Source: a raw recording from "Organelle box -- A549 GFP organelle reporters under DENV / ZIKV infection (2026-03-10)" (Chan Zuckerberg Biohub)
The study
Live A549 human lung adenocarcinoma cells, each well carrying one GFP-tagged organelle marker (NPM1, H2BC21, ACTB, SLC3A2 or G3BP1), were imaged in 3D every 6 h on a spinning-disk confocal under dengue infection, Zika infection or no infection (two control wells). The collection allows organelle markers to be compared across these conditions.

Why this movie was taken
It is one of 16 fields filmed with this marker in the dengue well (C4); fields of one well may overlap and are not independent replicates. Left: GFP-tagged SLC3A2, a plasma membrane marker, as a maximum projection that may not span the cells' whole depth (gamma 0.7, fixed contrast, brightest parts can saturate). Right: label-free phase, one plane, reconstructed from brightfield. Scale 0.353 µm per pixel. Only 4 frames, at 0, 6, 12 and 18 h after the first frame; filming began a few hours after virus was added, exact delay and dose not given. No channel reports which cells are infected. Cells can move, divide or detach unseen between frames. No correction for bleaching, drift or focus. The field was not chosen for what it shows.

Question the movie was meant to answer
Do the SLC3A2 signal, cell shape or cell number change over 18 h in the dengue well, and if so, does this differ from uninfected wells?

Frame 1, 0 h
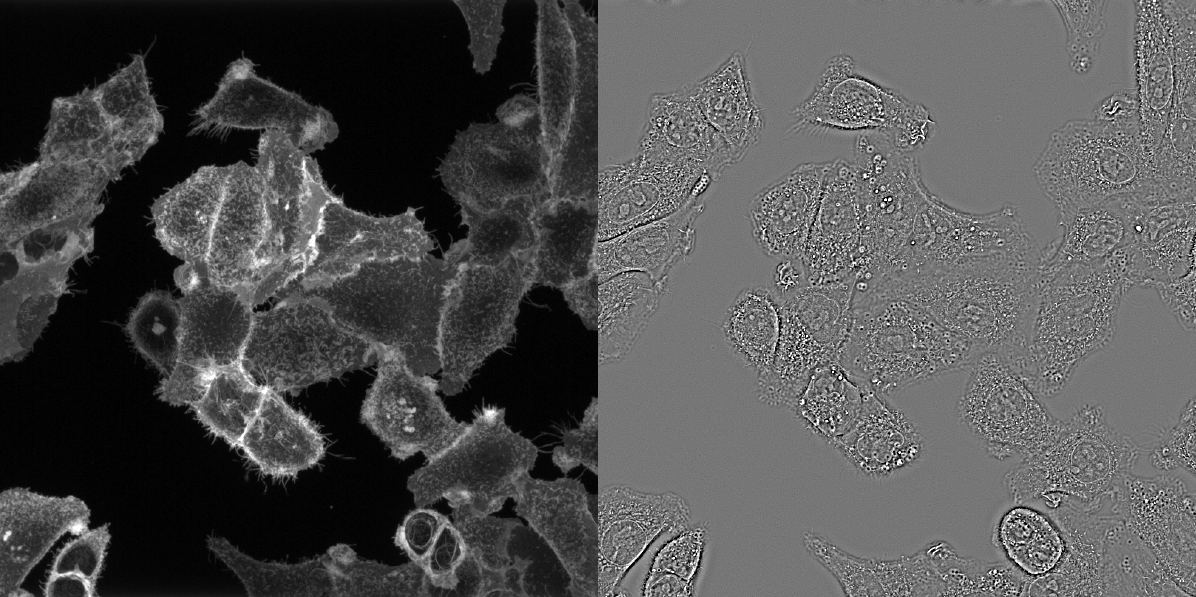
These are A549 lung carcinoma cells carrying GFP-tagged SLC3A2 (CD98hc), a single-pass glycoprotein that, in other work, pairs with light chains such as LAT1 to bring amino acid transporters to the plasma membrane and also binds β1 integrins. Its signal therefore outlines the cell surface and reflects both protein abundance and membrane folding. Dengue virus typically enters by endocytosis and replicates on remodelled ER, so any effect on this marker could come through altered synthesis, trafficking, adhesion or cell death. The movie asks whether such changes appear.

At this first time point, the cells are mostly spread and attached in loose islands with open substrate between them. SLC3A2 covers their surfaces in short, microvillus-like projections and extends into fine filopodia or retraction fibres at free edges. It is strongest along many contacts, where neighbouring membranes meet or overlap in projection. Perinuclear spots in some cells are probably endosomal or secretory pools. Brightness differs between neighbours, perhaps through expression or surface folding. Near the lower edge, a compact, phase-dense pair sharing a bright interface could be recent daughters, though cell-in-cell packing is possible. Nuclei and nucleoli look intact in many cells; nothing here identifies infection, and this is not a pre-infection baseline.

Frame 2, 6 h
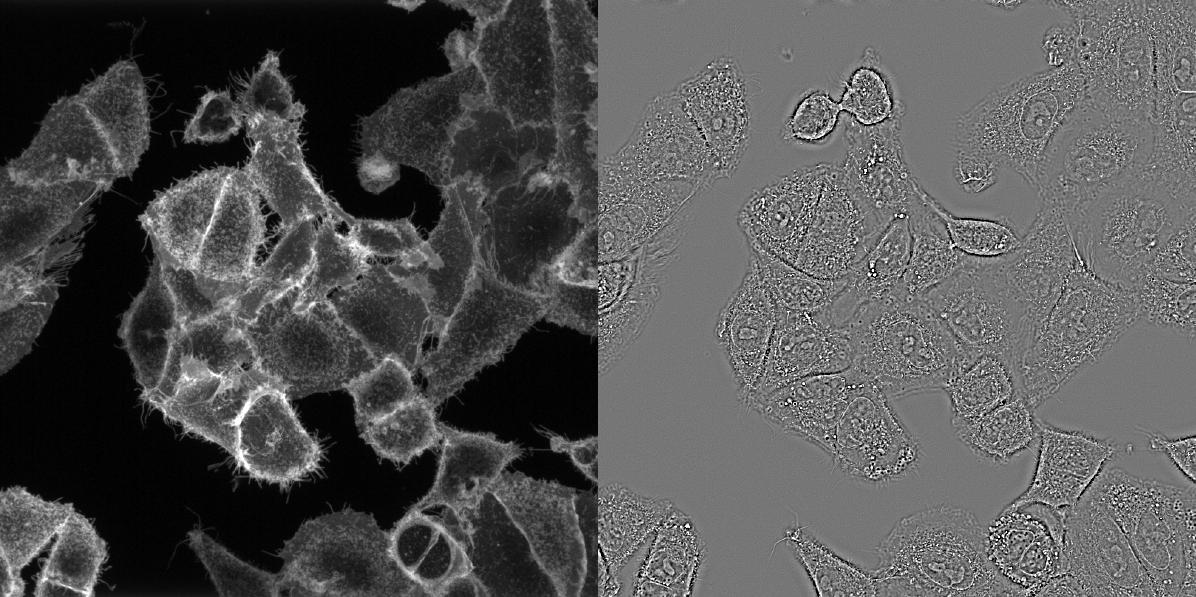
The cells keep proliferating and rearranging, and SLC3A2 stays at their surfaces with no field-wide loss or obvious move inward. Where one spread cell stood at the top of the central island, two small, rounded cells are now joined by a narrow neck in phase. They are probably its daughters in late cytokinesis. The cell that carried perinuclear spots has probably divided too: two compact cells share a bright interface in its place, and only fainter spots remain, in one of them. Neither mitosis was caught.

Within the island, neighbours have partly pulled apart, leaving small gaps spanned by SLC3A2-positive filaments, probably retraction fibres from contacts under tension, while the paired cells beside them keep their straight junction. Such turnover is ordinary for motile A549 cells.

The compact pair near the lower edge has stayed together for 6 h. Phase shows two nuclei side by side, one in each half of the ring, which suits two abutting cells, perhaps daughters, whose tops rise above the projected depth so that only their sides look bright. Cell-in-cell packing is not excluded. Nothing here distinguishes a dengue effect from normal growth.

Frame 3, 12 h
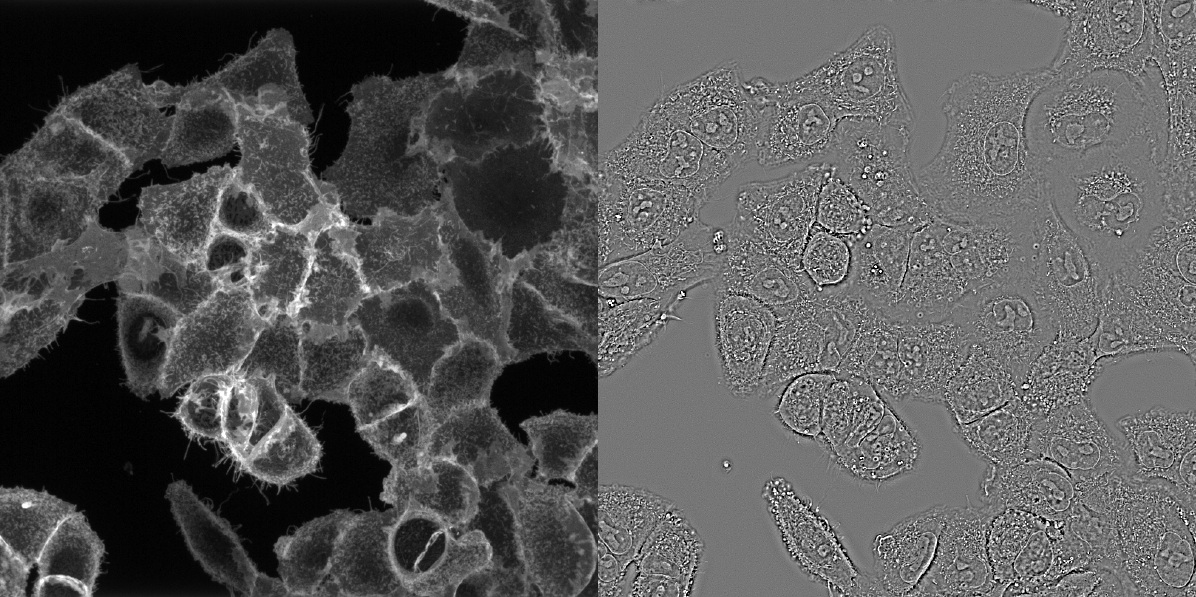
The cells keep dividing, spreading and closing the substrate between islands. The two small cells joined by a neck at 6 h have probably finished separating: two flattened cells with clear nuclei now occupy that site, helping bridge the central and left islands. Lower down, a left-island cell reaches the central island with a broad, thin SLC3A2-positive lamella, consistent with Rac-driven protrusion and new contacts. At the island's lower tip, the pair of cells seen at 6 h has become a compact cluster of about four, suggesting at least one division, perhaps with a neighbour drawn in.

Two small, phase-dense cells have replaced the right-hand member of the island's straight-junction pair, so they are probably its daughters. They look hollow in SLC3A2, probably because their tops rise above the projected depth. The same may apply to the ringed pair near the lower edge, whose partition has buckled. One presumed daughter of the spotted cell again carries a bright perinuclear patch, so that pool was not lost.

Two large, flat upper-right cells have dim SLC3A2, but both areas were about as dim at 6 h, so infection-induced loss is not shown. Most surfaces remain labelled and folded, with no widespread death.

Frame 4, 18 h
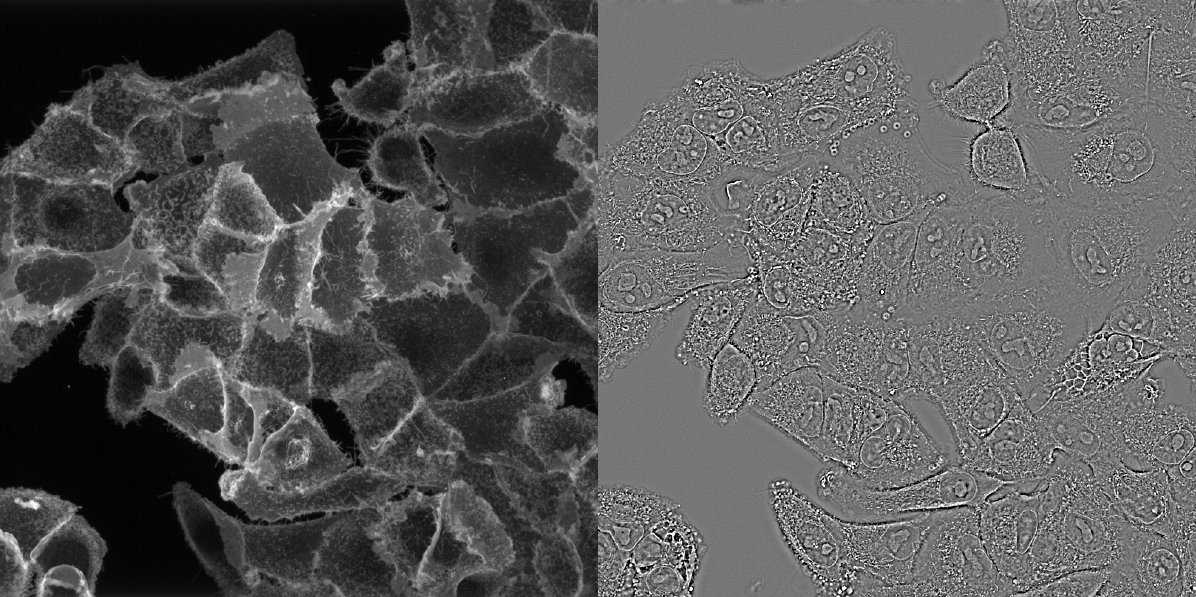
The monolayer keeps closing as cells flatten and slide their edges over neighbours, where broad SLC3A2-rich bands probably mark overlapping lamellae. Cells now cover about 81% of the field, from 73% at 12 h. Most of the right-hand gap has filled, and an elongated cell lies beneath the lower cluster, which has spread from a compact mound. One of its cells carries a small ring of folded membrane, possibly a dorsal ruffle.

Division also continues: in place of the large, thin upper cell, two compact cells remain joined by a narrow neck, probably daughters in late cytokinesis. The two "hollow" cells are now flat with labelled surfaces, supporting the depth explanation, and the ringed pair has apparently opened into spread cells sharing a straight junction.

Two cells now hold vacuole-like compartments about 2–5 µm wide around their nuclei: one stretched beside the right-hand gap, one at the lower-left edge. Both stay attached with surface SLC3A2. Zika can cause paraptosis-like vacuolation in other cells (PMC7508361), so a viral cause is plausible, but stress or early death could do the same. Averaged over covered area, SLC3A2 is about 9% lower than at 12 h, perhaps because cells flattened. Most nuclei look intact; nothing identifies infected cells.

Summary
SLC3A2 (CD98hc) is known to carry amino acid transporters to the plasma membrane and to associate with β1 integrins (PMC10562705), so its signal reports both surface supply and membrane folding. At 0 h, A549 cells formed loose islands, with SLC3A2 on microvillus-like projections, edge fibres and contacts. By 6 h, two rounded cells joined by a narrow neck had replaced one spread cell, probably after division, while gaps spanned by fibres showed contacts being remodelled. By 12 h, those probable daughters had flattened, two compact cells had replaced one of the paired island cells, the lower tip had grown from two cells to about four, and a thin lamella from a left-island cell helped bridge islands. By 18 h, the sheet was more continuous, broad SLC3A2-rich bands suggested overlapping lamellae, and another probable daughter pair was joined by a neck. The compact ringed pair had apparently opened into two spread cells, though its identity across 6 h gaps is inferred. Most cells remained attached with surface SLC3A2; two were vacuolated at 18 h.

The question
This movie answers partly. SLC3A2 shows no field-wide loss or move inward. Its mean over cell-covered area was steady to 12 h and about 7% below the start at 18 h. Cell shape shifts toward flatter, more contacting cells, covering 56% of the field at 0 h and 81% at 18 h. Cell number rises, from roughly 35 to roughly 50 nuclei by eye, with probable daughter pairs; cells can also cross the field edge.

Compared with four fields from the two uninfected wells, spreading and gap closure look alike: coverage rose there too, from 34–55% to 61–89%. Two things differ. Mean SLC3A2 rose 2–14% in those fields but fell in this one and, by about 14%, in a second dengue field; shared bleaching alone would not explain opposite trends. Vacuolated cells appeared at 18 h in both dengue fields and in none of the four control fields, though controls held a few granular or dying cells. One dengue well, unmarked infection and no pre-virus frame mean these are leads, not proof of a dengue effect.

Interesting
1. Large, flat upper-right cells carry dim, smooth SLC3A2 beside textured neighbours at 12 h. Uninfected wells also contain large, flat, dim cells, so infection is not needed. They may have fewer microvilli or less protein; restricted projection depth could contribute. Confidence in the difference is high, in its cause low. Full z-stacks and a general membrane dye would separate these.

2. Broad SLC3A2-rich bands with ragged edges lie over neighbours at 18 h, and similar bands occur in an uninfected well. They may be lamellae sliding over cells as the islands close, rather than protein recruited to junctions. Confidence is moderate. Sparsely labelled cells imaged in 3D every few minutes, with and without Rac inhibition, would test this.

3. Two cells contain perinuclear vacuole-like compartments at 18 h, as do about three in a second dengue field. These could be swollen ER, endosomes or macropinosomes, from infection, stress or early death; Zika causes paraptosis-like vacuolation in human myoblasts (PMC7508361). Confidence in vacuolation is high, in a viral link low to moderate. ER and endosome markers, a death dye, viral antigen staining and blinded counts across replicate wells would help.

